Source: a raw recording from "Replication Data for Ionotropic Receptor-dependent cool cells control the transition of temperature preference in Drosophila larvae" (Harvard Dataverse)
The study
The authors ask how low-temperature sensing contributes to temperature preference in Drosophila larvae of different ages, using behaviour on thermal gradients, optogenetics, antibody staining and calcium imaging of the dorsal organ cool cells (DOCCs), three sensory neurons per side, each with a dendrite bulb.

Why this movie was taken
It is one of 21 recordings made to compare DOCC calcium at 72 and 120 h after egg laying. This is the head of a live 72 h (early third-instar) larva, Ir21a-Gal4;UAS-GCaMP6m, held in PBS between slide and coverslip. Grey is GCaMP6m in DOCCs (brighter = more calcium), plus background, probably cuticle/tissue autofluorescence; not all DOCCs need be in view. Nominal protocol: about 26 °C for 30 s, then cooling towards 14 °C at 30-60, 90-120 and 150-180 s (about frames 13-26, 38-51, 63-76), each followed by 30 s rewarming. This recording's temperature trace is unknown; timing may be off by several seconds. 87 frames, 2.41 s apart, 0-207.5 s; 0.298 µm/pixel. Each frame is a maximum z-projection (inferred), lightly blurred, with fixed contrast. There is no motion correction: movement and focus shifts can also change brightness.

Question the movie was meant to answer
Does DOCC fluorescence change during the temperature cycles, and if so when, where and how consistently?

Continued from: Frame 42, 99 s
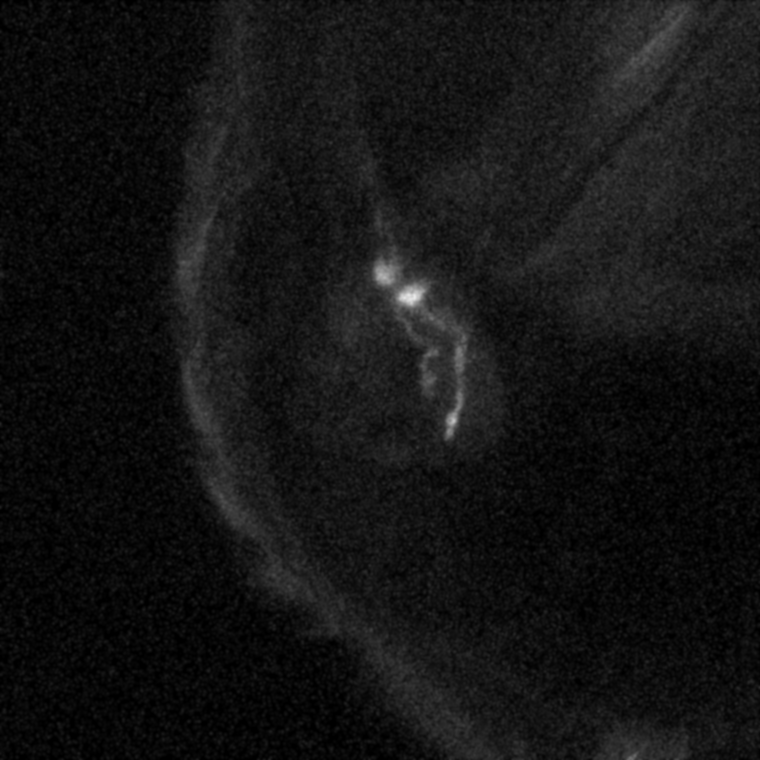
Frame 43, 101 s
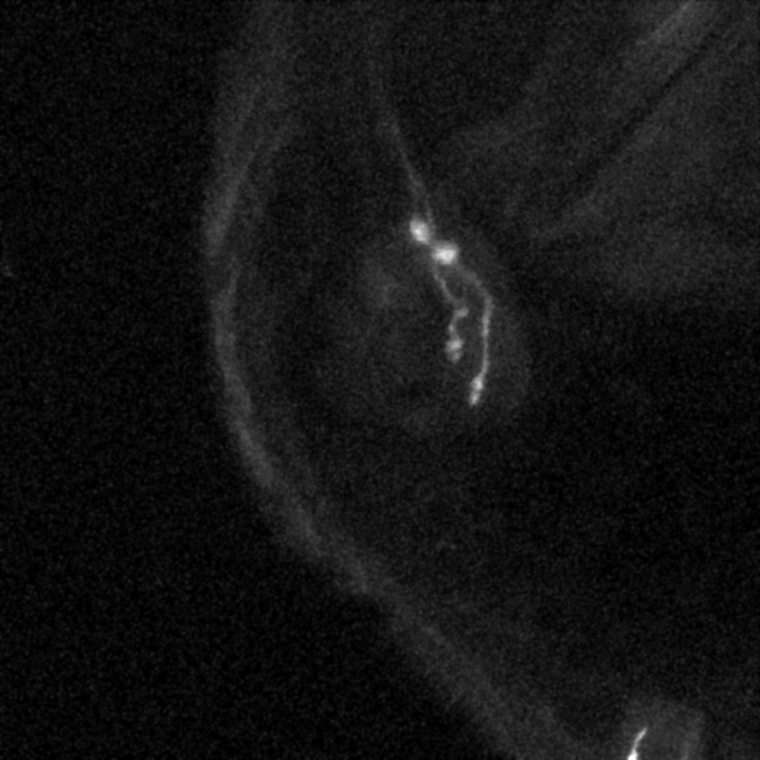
The DOCCs remain switched on about 11 s into the nominal second cooling, so the rebound at 99 s was the start of a second sustained activation and not a flicker. GCaMP6m stays high in both visible cell bodies and the longer dendrite. The body nearer the axon, the shorter dendrite's swollen ending and the axon-like strand all gain signal. Calcium may still be climbing in this cell, which started later than its neighbour, but the head shifts again and these structures sharpen together after the blur at 99 s, so focus probably supplies part of the gain.

The shorter dendrite's ending now stands out as a distinct swelling, supporting its identity as a second bulb that takes part in this cycle too. The third DOCC is still not separate, and its dendrite strand, which showed clearly at 46 s, is missing. It has probably not yet switched on, as in the first cycle, when it lagged its neighbours by about 12 s.

The same head movement brings a bright process of the putative opposite dorsal organ back into view. It is probably active as well, but its low phase between the two cycles was out of view.

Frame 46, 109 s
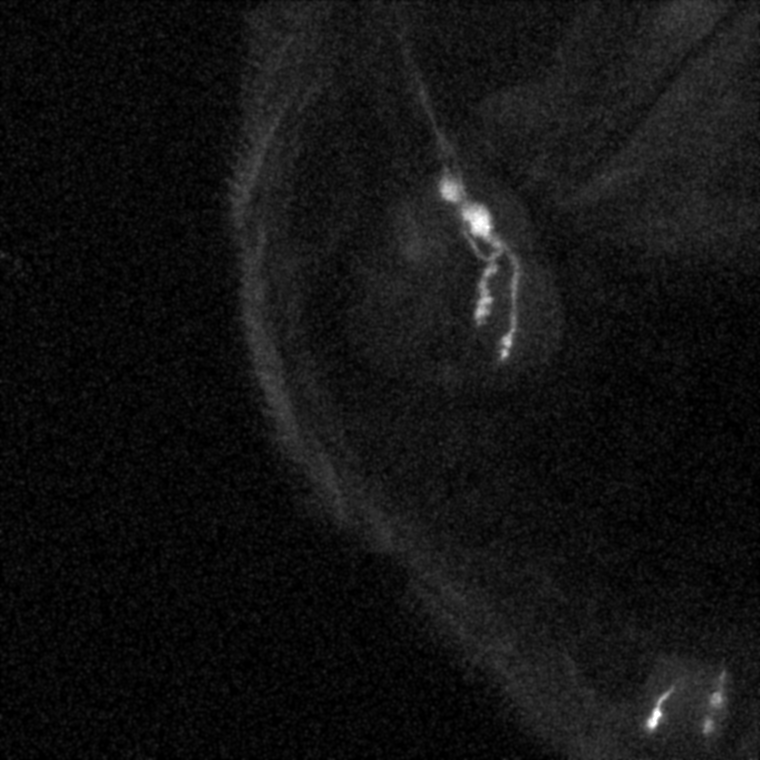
The DOCCs keep their calcium high about 19 s into the nominal second cooling, and the third cell now joins its neighbours. From 106 s the body nearer the dendrites becomes larger and brighter, and a second strand links it, by way of the longer dendrite's base, to the shorter process, closing a small loop. Neither was visible at 101-104 s. That process also thickens and brightens, as expected if two dendrites share it. The third cell thus follows the leading cell by roughly 10 s, much as in the first cycle, which again suits a B-type DOCC needing more cooling. The head turn helps to show it, and its body still overlaps its neighbour, so the exact onset is uncertain.

The cell body nearer the axon and the longer bulb look slightly weaker by 109 s while the body nearer the dendrites brightens, so tilt or focus explains those small dips better than a shared calcium fall. The response is sustained like the first.

The same turn brings two bright endings of the putative opposite organ into view, one stronger than the other. They are probably active as well, but their emergence cannot be read as a calcium rise.

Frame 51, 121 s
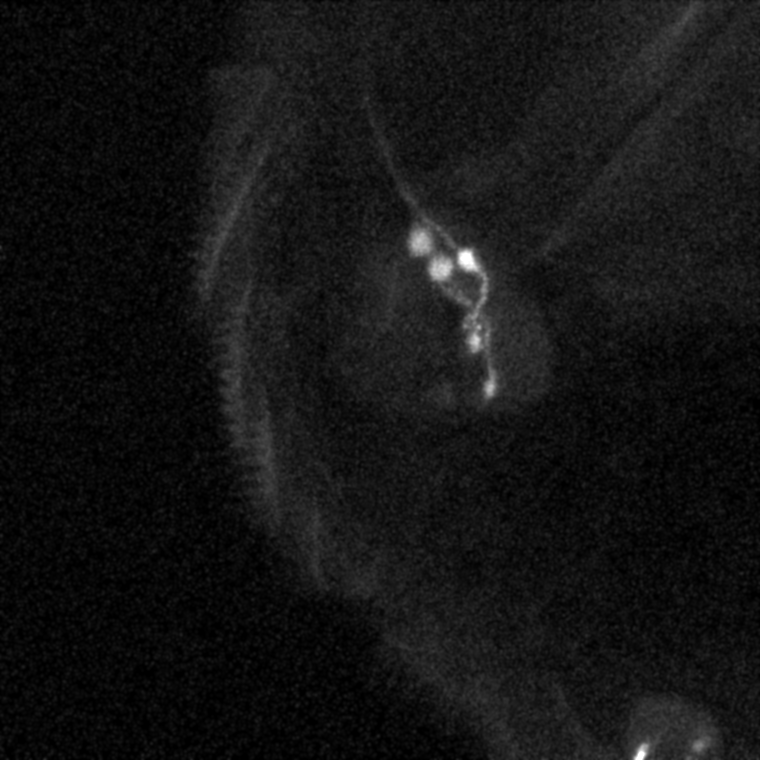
All three DOCCs hold high calcium to the nominal end of the second cooling, so the third cell does take part in this cycle, as suspected at 109 s. As the larva gradually rolls its head and the cuticle folds, the broad body splits from 111 s, and by 118 s three bright cell bodies stand apart, the smallest again brightest. All three were nearly at background at 94 s in a broadly similar orientation, so the third cell's calcium fell with its neighbours' and recovered after them, and was not merely revealed by rotation. The head has now made much the same swing during both cold phases, so the movement may be tied to temperature, either as behaviour or as a thermal shift of the preparation.

The roll again shows two parallel dendrites from the larger bodies meeting the smallest cell's dendrite; beyond that junction the shorter process bunches into loops above its bulb, probably going slack. By 121 s the larger bodies and their dendrites look softer and slightly dimmer, while the smallest body stays bright. Tilt or focus fits this better than a shared calcium fall, and rewarming has nominally only just begun. The opposite organ's endings are slipping out of view, which says nothing about their calcium.

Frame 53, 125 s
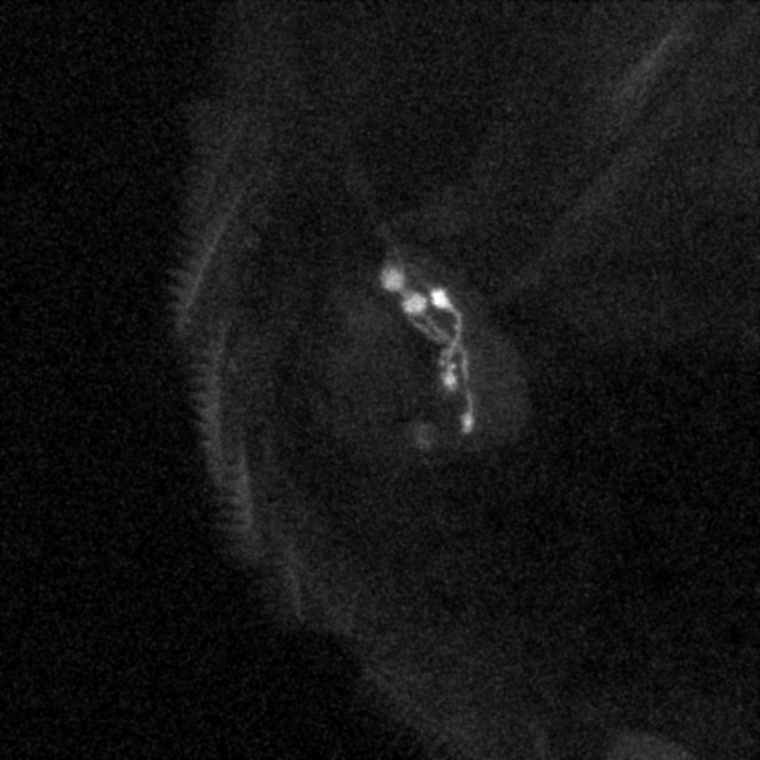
All three DOCCs keep high calcium about 5 s into nominal rewarming, with at most a slight dip by 125 s, so the second switch-off has barely begun if at all. The first cycle also stayed high at this stage, and the simplest shared explanation is still that the tissue warms later than the nominal protocol. The two larger cell bodies lose only a little signal, and their paired dendrites sharpen, so their softness at 121 s came from focus and not falling calcium.

The larva keeps moving its head, carrying the organ and cuticle together. The axon bundle fades to a short stub by 125 s while the cell bodies and dendrites stay bright, which fits tilting out of focus better than calcium loss confined to the axons.

The hazy spot returns beside the longer bulb, strengthening to 125 s. As in the first cycle, it was missing while the DOCCs switched on and comes up late in their active phase, just as their signal is about to fall. A DOCC bulb should follow its own cell, so a separate structure, or one moved through focus by the temperature cycle, is more likely. No neurite visibly reaches it.

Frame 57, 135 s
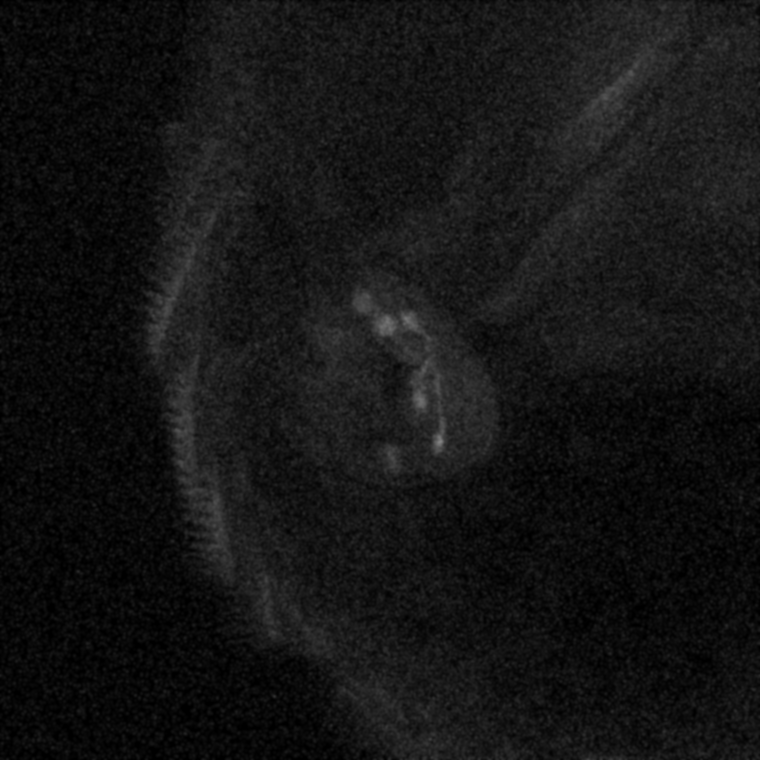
The DOCCs are now switching off for the second time. GCaMP6m falls steadily from about 128 s in all three cell bodies and their dendrites, probably as warming closes the cold-activated channels and the cells clear calcium. The organ drifts with the head but keeps nearly the same pose, while the cuticle spines and surrounding tissue hold their contrast, so loss of focus cannot easily explain the shared drop.

The fall starts about 5-8 s after nominal rewarming, against 12-17 s in the first cycle. The lag therefore varies, perhaps because the real temperature cycle drifts against the nominal timing.

The three cell bodies fall together, each reaching half its drop within about a second of 130 s. The smallest cell, brightest at 125 s, ends level with or just below its neighbour, as it did in the first fall; it also sat below that neighbour before the first cooling, so this is a return to the resting order and not clear proof of faster clearance. The bulbs trail the bodies by about 2-5 s, the longer one most. They may clear calcium more slowly, though slight tilt could contribute. The hazy spot is still near its peak as the neurons fall, which again sets it apart from the DOCCs.

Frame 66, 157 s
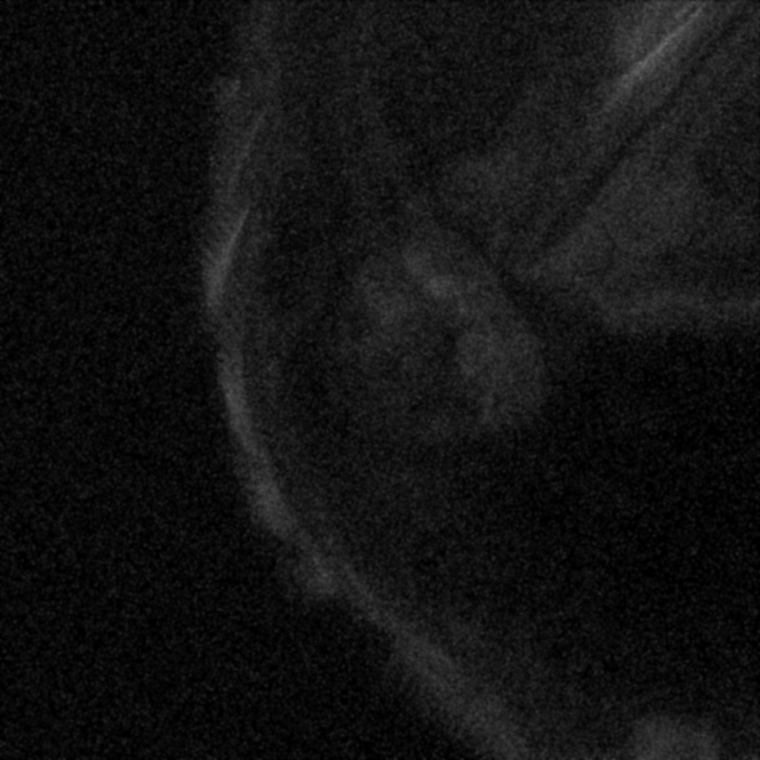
The DOCCs complete their second switch-off and have not visibly fired again by 157 s, about 7 s into the nominal third cooling. GCaMP6m keeps falling in all three cell bodies and both dendrite paths, and by 145 s only faint bodies and dendrite traces remain. The organ's pose barely changes up to then and the cuticle spines stay distinct, so this is best read as calcium clearing after warming. The longer bulb, still bright at 135 s, also drops to near background, so it was delayed at most and not exempt.

From 150 s the larva turns its head and the folded cuticle smooths. The remaining signal reduces to two dim bodies without resolvable dendrites, but tilt now contributes, so it gives no reliable resting level. The absent rebound probably means the tissue has not yet cooled enough, since the second response also lagged.

The hazy spot persists to 145 s while the bulbs fade, then vanishes with the turn. This again favours a non-DOCC structure.

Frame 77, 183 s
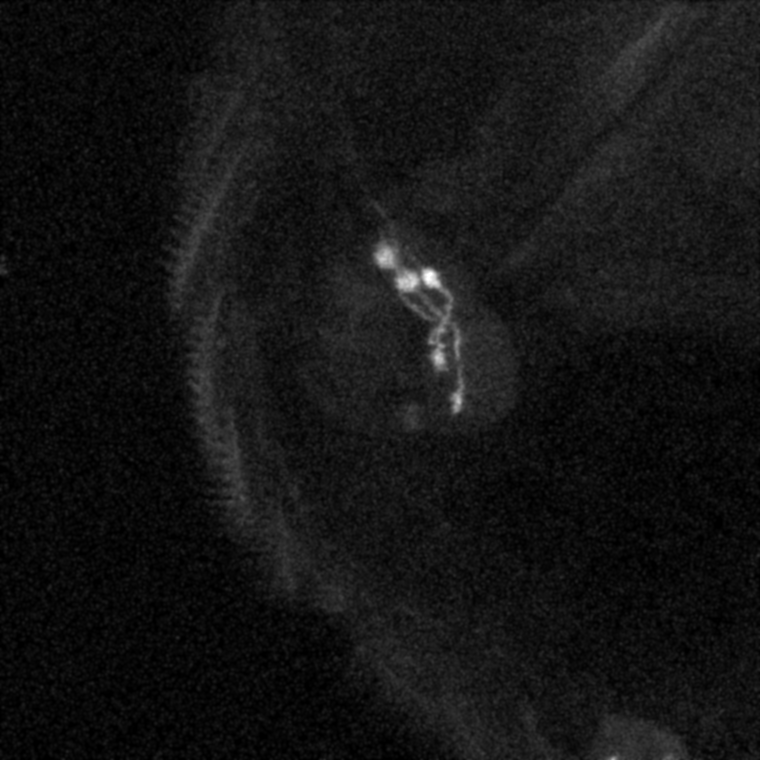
The DOCCs activate for a third time, so their calcium has risen in every cycle, and again the cells switch on in sequence. At 162 s one blurred cell body, its axon-like strand and the long dendrite appear faintly; at 164 s this middle cell and its bulb are bright while the body nearer the axon and the shorter dendrite are only starting; by 166 s both are high. A faint third body appears at 169 s and, with its dendrite strand, is bright by 171-174 s, about 7-10 s after the first. The order matches the second cycle, probably because each cell's cold-activated channels open at a different temperature or speed. Better focus adds sharpness, but the surrounding tissue does not brighten to match.

The opposite organ gives better evidence this time. Its rounded tissue is already in view at 157-159 s without bright endings; faint ones show at 162 s and two are bright by 164-166 s, so the response is probably bilateral.

As the larva rolls its head, the third body separates fully. All three remain high at 183 s, with no clear switch-off just after nominal rewarming. The three onsets are about 65 s apart, not 60, so cooling probably reaches the cells' threshold later in each cycle. The hazy spot returns late with this pose, still without a visible neurite.

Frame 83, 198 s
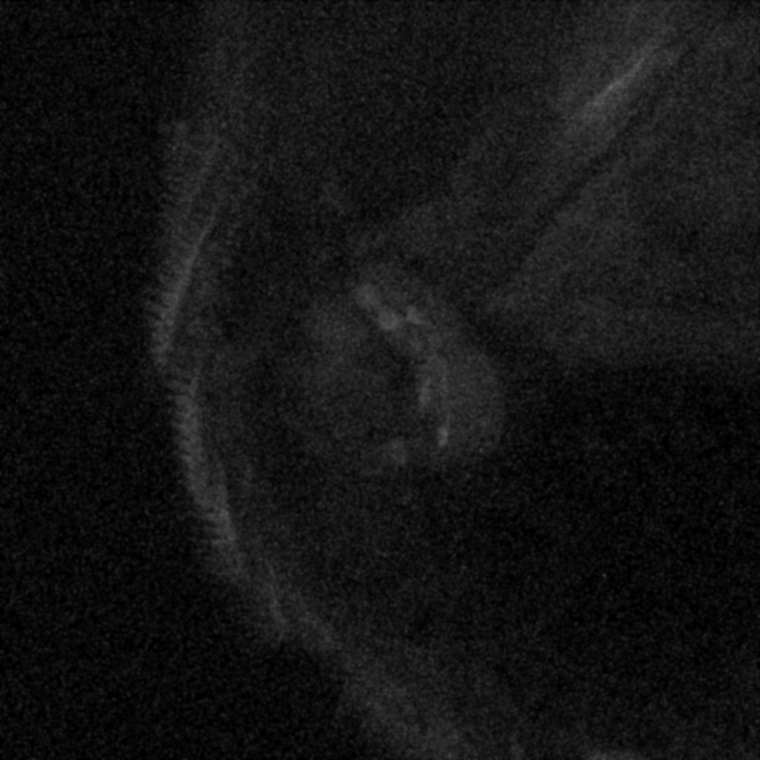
The DOCCs switch off for the third time, so each calcium rise in this recording has been followed by a fall. GCaMP6m declines in all three cell bodies and their dendrites from about 186 s and is near background by 198 s. The cells drift with the head but keep their arrangement, and the cuticle spines stay distinct, so calcium clearance, probably as warming closes the cold-activated channels, explains this better than defocus.

The smallest cell again starts brightest, draws level with its neighbour by 188 s and is slightly below it by 191 s, as in both earlier falls. The bodies reach half their drop within about 2 s of each other, so this mostly restores the resting order. The longer bulb again trails by 2-4 s and remains among the last bright points, a better sign of a real local difference. The hazy spot barely changes, favouring a non-DOCC structure.

Switch-offs come only about 55 s apart while onsets come about 65 s apart, so the active phases shorten, from roughly 43 to 30 to 20 s. Sister recordings of other larvae show the same pattern, so it is not peculiar to this animal. A drifting temperature cycle, with each cooling a little later or weaker, is the simplest explanation, but adaptation shared by all DOCCs is not excluded without the trace.

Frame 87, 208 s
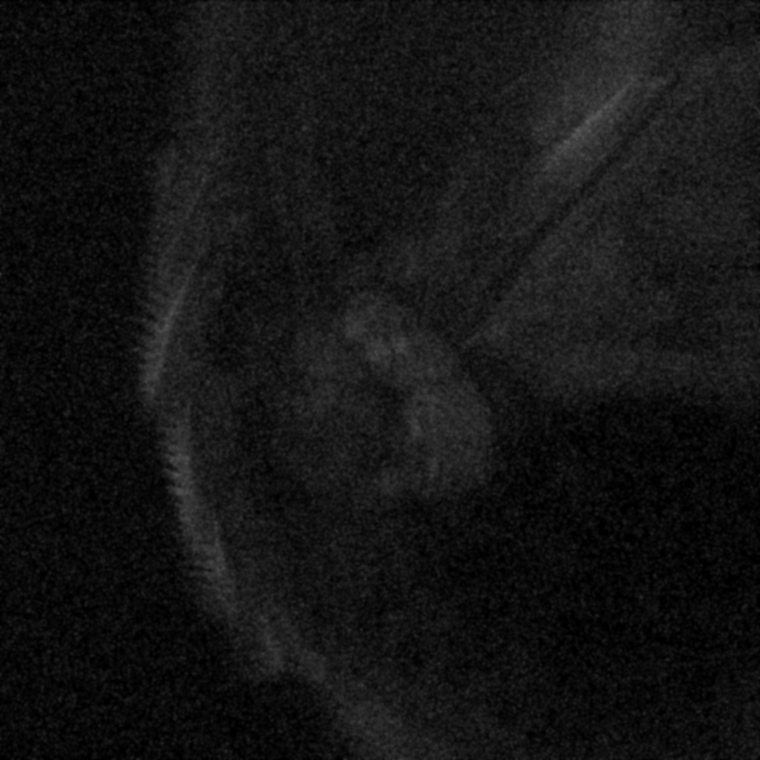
The DOCCs finish their third switch-off and end the recording quiet. GCaMP6m in the three cell bodies sinks a little further, until they barely stand out from the surrounding ganglion tissue, and the dendrites shrink to faint traces. The longer bulb, still distinct at 198 s, fades by about 205 s, so it again falls last. The head shifts slightly, but the cuticle spines stay sharp and the organ's tissue outline stays visible, so calcium clearance in warming tissue remains the best explanation, with tilt perhaps contributing in the thin dendrites.

The hazy spot outlasts the bulb to 203 s, then also dims. In each cycle it was lost as the DOCCs switched on and regained late in their active phase, so it is probably not a DOCC bulb, though focus shifts could contribute to its cycle.

Overall, DOCC calcium rose and fell three times, with all three cells active in each cycle. The two larger cells switched on first and the smallest about 7-14 s later, whereas all three switched off nearly together. The cycles repeat consistently, but their timing varies, and without the temperature trace, sensitivity cannot be measured.

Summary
The dorsal organ cool cells (DOCCs) report cold to the larval brain. Earlier work showed that cooling depolarises them through Ir21a, Ir25a and Ir93a, and the calcium that enters is what GCaMP6m reports. At 0-29 s the cells showed a low but visible signal. Calcium jumped between 29 and 31 s in two cell bodies, their dendrites, a bulb and the axon-like strands, and stayed high to about 72 s. The third, smallest cell was still dim at 34 s and joined only at about 43-46 s. All three switched off to near background by 94 s, probably as the tissue warmed. They reactivated one after another at 96, 99 and about 106 s, stayed high to about 125 s and were low by 145 s. A third activation ran through the same order at 162, 164-166 and 169-171 s and faded from 186 s to near background by 198 s. The late cell is probably the B-type DOCC, which in other work needs more cooling and responds more slowly than the two A-type cells (PMC11459462). The opposite dorsal organ, dim at 0-22 s and 157-159 s, showed bright endings in each active phase. The head shifted throughout; its swing repeated with the temperature cycle after 30 s, so it may be behaviour or a thermal shift of the preparation.

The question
Yes, DOCC fluorescence changed in every cycle, but the movie answers only partly. Rises are visible from frames 13-14, 40-42 and 67-70, and falls at frames 31-40, 54-61 and 78-83. The falls are the cleanest evidence, because pose and cuticle detail barely changed. The changes spanned cell bodies, dendrites and bulbs. All three cells were active each time, in a staggered order at onset and nearly together at switch-off. Timing was less consistent: the first cell rose about 1, 4-7 and 9-12 s after nominal cooling, and high phases shortened from about 43 to 30 to 20 s. Sister recordings shorten too, which points to the stimulus or a shared adaptation and not to this larva alone. Without the temperature trace, thresholds and sensitivity cannot be measured, and one larva cannot compare ages.

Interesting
1. The DOCCs end dimmer than they began: cell bodies and dendrites clear at 0 s almost vanish at 208 s. Most of the drop comes by the first rewarming, and sister larvae, one of them almost motionless, show the same step. The cells may therefore be partly active at the starting temperature, as expected if A-type DOCCs switch on near 32 °C, and be silenced by further warming. I am moderately confident; bleaching or adaptation could contribute. Test with logged temperature, a constant-temperature control and a calcium-insensitive red marker.

2. The cells switch on in sequence: the cell with the long dendrite leads in cycles two and three, its larger neighbour follows within 2-5 s, and the smallest comes 7-14 s after the first in every cycle. This could spread the organ's response over a range of temperatures. Confidence in the smallest cell's delay is fairly high, because in cycle one it was resolved and still dim; its B-type identity is likely but unproven. Movement blurs exact times. Test with slow ramps, logged temperature and a B-type marker.

3. The shorter dendrite path bunches into loops in some head poses (68, 121 s) and is more open in others (41 s). Slack could protect dendrites from stretching. The shape change is clear, its function a guess. Test by tracing dendrites in 3D during imposed head bending while recording calcium at constant temperature.

